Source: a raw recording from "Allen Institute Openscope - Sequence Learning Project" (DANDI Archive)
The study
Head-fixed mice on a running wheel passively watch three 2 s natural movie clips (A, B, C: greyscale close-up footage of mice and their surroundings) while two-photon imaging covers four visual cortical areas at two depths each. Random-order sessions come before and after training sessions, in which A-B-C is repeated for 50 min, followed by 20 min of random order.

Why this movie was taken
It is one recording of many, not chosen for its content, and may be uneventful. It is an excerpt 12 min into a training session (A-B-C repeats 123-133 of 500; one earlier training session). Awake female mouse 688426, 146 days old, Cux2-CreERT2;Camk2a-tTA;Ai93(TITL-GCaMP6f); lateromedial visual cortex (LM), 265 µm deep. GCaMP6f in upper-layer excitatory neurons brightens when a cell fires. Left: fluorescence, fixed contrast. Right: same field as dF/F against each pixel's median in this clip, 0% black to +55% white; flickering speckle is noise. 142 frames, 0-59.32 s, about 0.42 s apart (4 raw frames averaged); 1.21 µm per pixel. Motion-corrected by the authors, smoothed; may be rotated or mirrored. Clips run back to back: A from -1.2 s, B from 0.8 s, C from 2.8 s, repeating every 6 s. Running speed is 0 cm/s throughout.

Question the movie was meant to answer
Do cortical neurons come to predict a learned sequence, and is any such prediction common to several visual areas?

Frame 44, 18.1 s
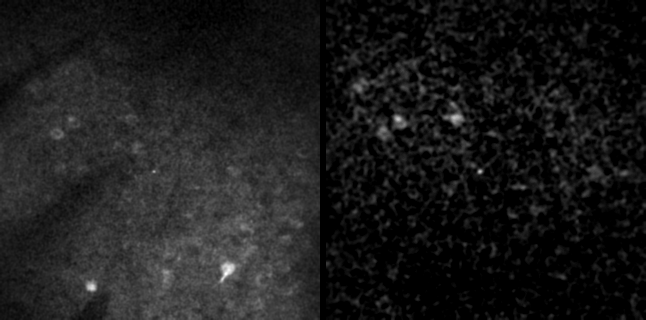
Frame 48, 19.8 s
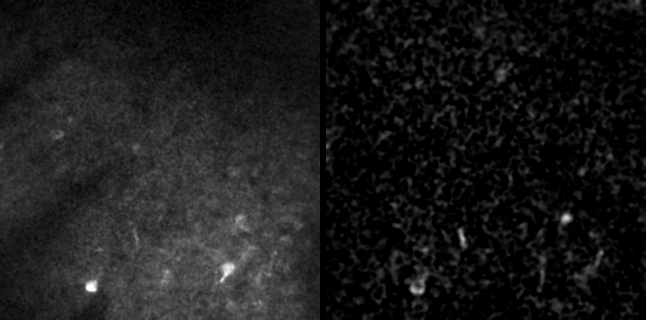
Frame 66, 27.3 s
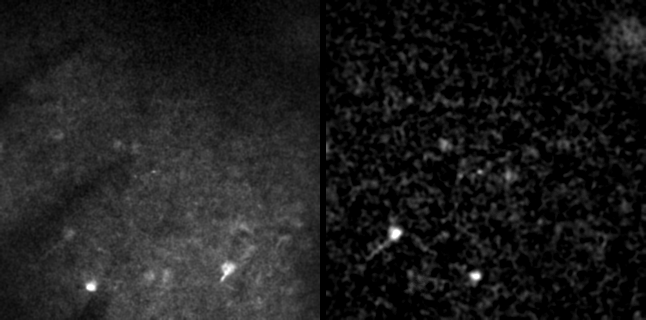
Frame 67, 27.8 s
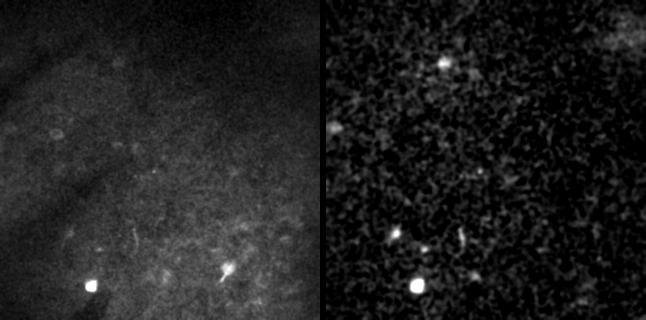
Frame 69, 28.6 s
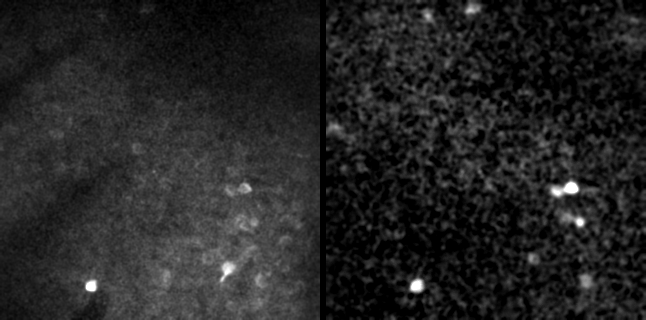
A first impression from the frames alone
Pinpoint calcium signals recur at fixed spots for about 15 s, out of step with every bright soma. Seen: one punctum stands at the same spot in the sheets at 18.1, 18.5, 20.2, 23.6, 25.2, 26.9, 27.3, 27.8, 30.3, 31.6 and 32.0 s (first noted at 17.2 s). It is not clear at 21.9 s, before 17 s, or in the sampled frames from 33.7 s on. A second, weaker punctum accompanies it at 26.9, 27.3, 30.3, 31.6 and 32.0 s. Both persist when the vessel-side soma is near its median (30.3 s), so they are not simply its dendrites. Established: one GCaMP6f transient decays in well under a second to about a second, so this needs repeated or sustained calcium entry. Inference: boutons of a tonically firing axon, a dendrite in cross-section from an out-of-plane cell, or a local spine or bouton plateau. The earlier note mentioned one punctum but not its long epoch, its gap or its partner. A few µm of axial shift could also bring a bright structure into focus.

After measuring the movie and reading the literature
A single axon fires in unusually long bouts
Two pinpoint spots that lit up together for about 18 seconds are most likely two swellings (boutons) on one thin nerve fibre, and the same two-spot fibre was found active again in both other recordings of this mouse, briefly one day earlier and for about 14 seconds a week later.

What could not be tested comes first: there is no electrical record, z-stack, stain or full-rate trace, so 'axon', 'spikes' and the soma's position are inferred. One axon in one mouse was counted, and I claim no wider group.

What is seen is firm. Two fixed micron-scale beads about 24 µm apart light together from about 17 to 35 s. A thin bent line with a small mid-bead joins them in the average. The brighter bead rises sharply at 17.25, 22.7 and 31.1 s and sinks partway between. Ordinary repeated bursts of firing explain this without any special sustained calcium entry.

The same pair recurs in 2 of 2 other movies of this mouse. A day earlier it fires briefly, at identical registered pixels. A week later it is lit from about 2.5 to 16 s, with mid-bead and link visible, within 1-2 px of the predicted place. I missed this at first by reading an off-centre pixel. A joint test at the predicted spacing was met by 0 of 1,500 random places in each movie.

Several measurements count against a tidy story. The beads are not independent of the vessel-side soma: r = 0.36 exceeds 127 of 127 circular shifts, and a week later r = 0.54, p = 0.047. Yet only 2 of 15 soma rises bring a step in the brighter bead, against 13 of 15 at the soma's likely neurite, and the day before the coupling is -0.16. Shared drive is possible; being that soma's neurite is unlikely. A week later the brightness order reverses and frame-to-frame correlation is only 0.14.

Could processing have made it? The median-based dF/F can hide or invert steady signals, but the pair is seen in raw frames. Averaging lit frames selects for the bead used to choose them, not for its partner or the link. Four-frame averaging blurs kinetics, so single transients are unresolved. There are no duplicate frames, motion is at most 0.1 px, and texture gives no sign of refocusing in either long bout, although that measure was not calibrated. The one-minute excerpts leave bout frequency open.

Clip locking is absent (p = 0.73 over 9 cycles), at low power.

The nearest paper opened is PMC12488484: co-active boutons on single axons followed over days in striatum. PMC6664352 explains beads brighter than shaft. No source paper was found. What is left as new is small: an identifiable axon in a soma-imaging plane with 14-18 s bouts in 2 of 3 excerpts. Its rarity is unproven.

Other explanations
1) NEURITE OF THE VESSEL-SIDE SOMA, or drive shared with it. About 7% for being its neurite; shared drive cannot be excluded. For: r = 0.36 here, above 127 of 127 circular shifts; week later r = 0.54, p = 0.047. Against: 2 of 15 soma rises followed, with the control neurite at 13 of 15; day before r = -0.16, 0 of 7 soma rises followed.
2) THIN DENDRITE OR TWO SPINES of an out-of-plane cell. About 8% (overlaps with 1). Beads brighter than the shaft favour an axon; not decisive.
3) FOCUS SHIFT. About 2%. Static texture matches equally inside and outside the epoch here (0.981, 0.981, 0.980) and in the week-later movie (0.976-0.979); motion at most 0.1 px. The depth sensitivity of that measure was not calibrated: no z-stack was supplied. The match to the day-before movie (0.73) is only a rough indication.
4) LOCAL PLATEAU without spikes. About 2%: two beads 24 µm apart plus the link light together.
5) NOISE, PROJECTION OR EXCERPTING. See full report; about 1%.
6) CLIP-LOCKED OR PREDICTIVE RESPONSE. Phase-locking test over 9 full cycles p = 0.73; activity is confined to about 3 of them. The week-later bout came during random-order clips. Not supported, low power.
7) LOCOMOTION. This clip has none. The week-later bout ends as running starts (about 15 s), but later stationary and running periods do not differ (129 and 103 raw units). Not supported, n = 1.
8) EPILEPTIFORM EVENTS. Not supported: those are brief and spatially broad (PMC5604087).

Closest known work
NEAREST: PMC12488484 (opened in passages). GCaMP6s in corticostriatal axons of awake mice; boutons on one axon share most transients, some are bouton-specific, imaged longitudinally. Same: co-active boutons on one axon over days. Differs: viral label, striatum, motor learning. Left as new: only this instance, in a soma-imaging plane of LM, with 14-18 s bouts in 2 of 3 one-minute excerpts.
PMC6664352 (opened in passages): review; bouton calcium reflects spiking, exceeds that of flanking axon, and varies more than 10-fold between boutons of one cell.
PMC5792425 (opened in passages): structural persistence of layer 2/3 boutons in mouse visual cortex; its calcium imaging was of neurons, not boutons.
PMC5604087 (opened in passages): aberrant events in Ai93 lines, 1 of 7 Cux2;Camk2a-tTA;Ai93 mice; brief and large, unlike this.
PMC13543906 (abstract only): cholinergic varicosities in mouse cortex; another cell type.

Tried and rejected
Parent search over every pixel: only A, B and the link stand out; best other site r = 0.39, beside the vessel-side soma. A change of B/A ratio across bursts (0.40±0.06, then 0.57±0.04 and 0.59±0.06) was found after the fact, and day-before ratios scatter as widely; dropped. My earlier statement that the pair was absent a week later was wrong and is withdrawn. My earlier statement that the vessel-side soma is simply uncoupled is narrowed. Other puncta: (228,184) and (199,164) co-vary at 0.69 with each other; day before, (272,182), (266,181) and (107,263) co-vary at 0.76-0.79; not pursued. First duration test used a median baseline and missed the puncta; replaced. Checks failed and were rerun as 34-36.

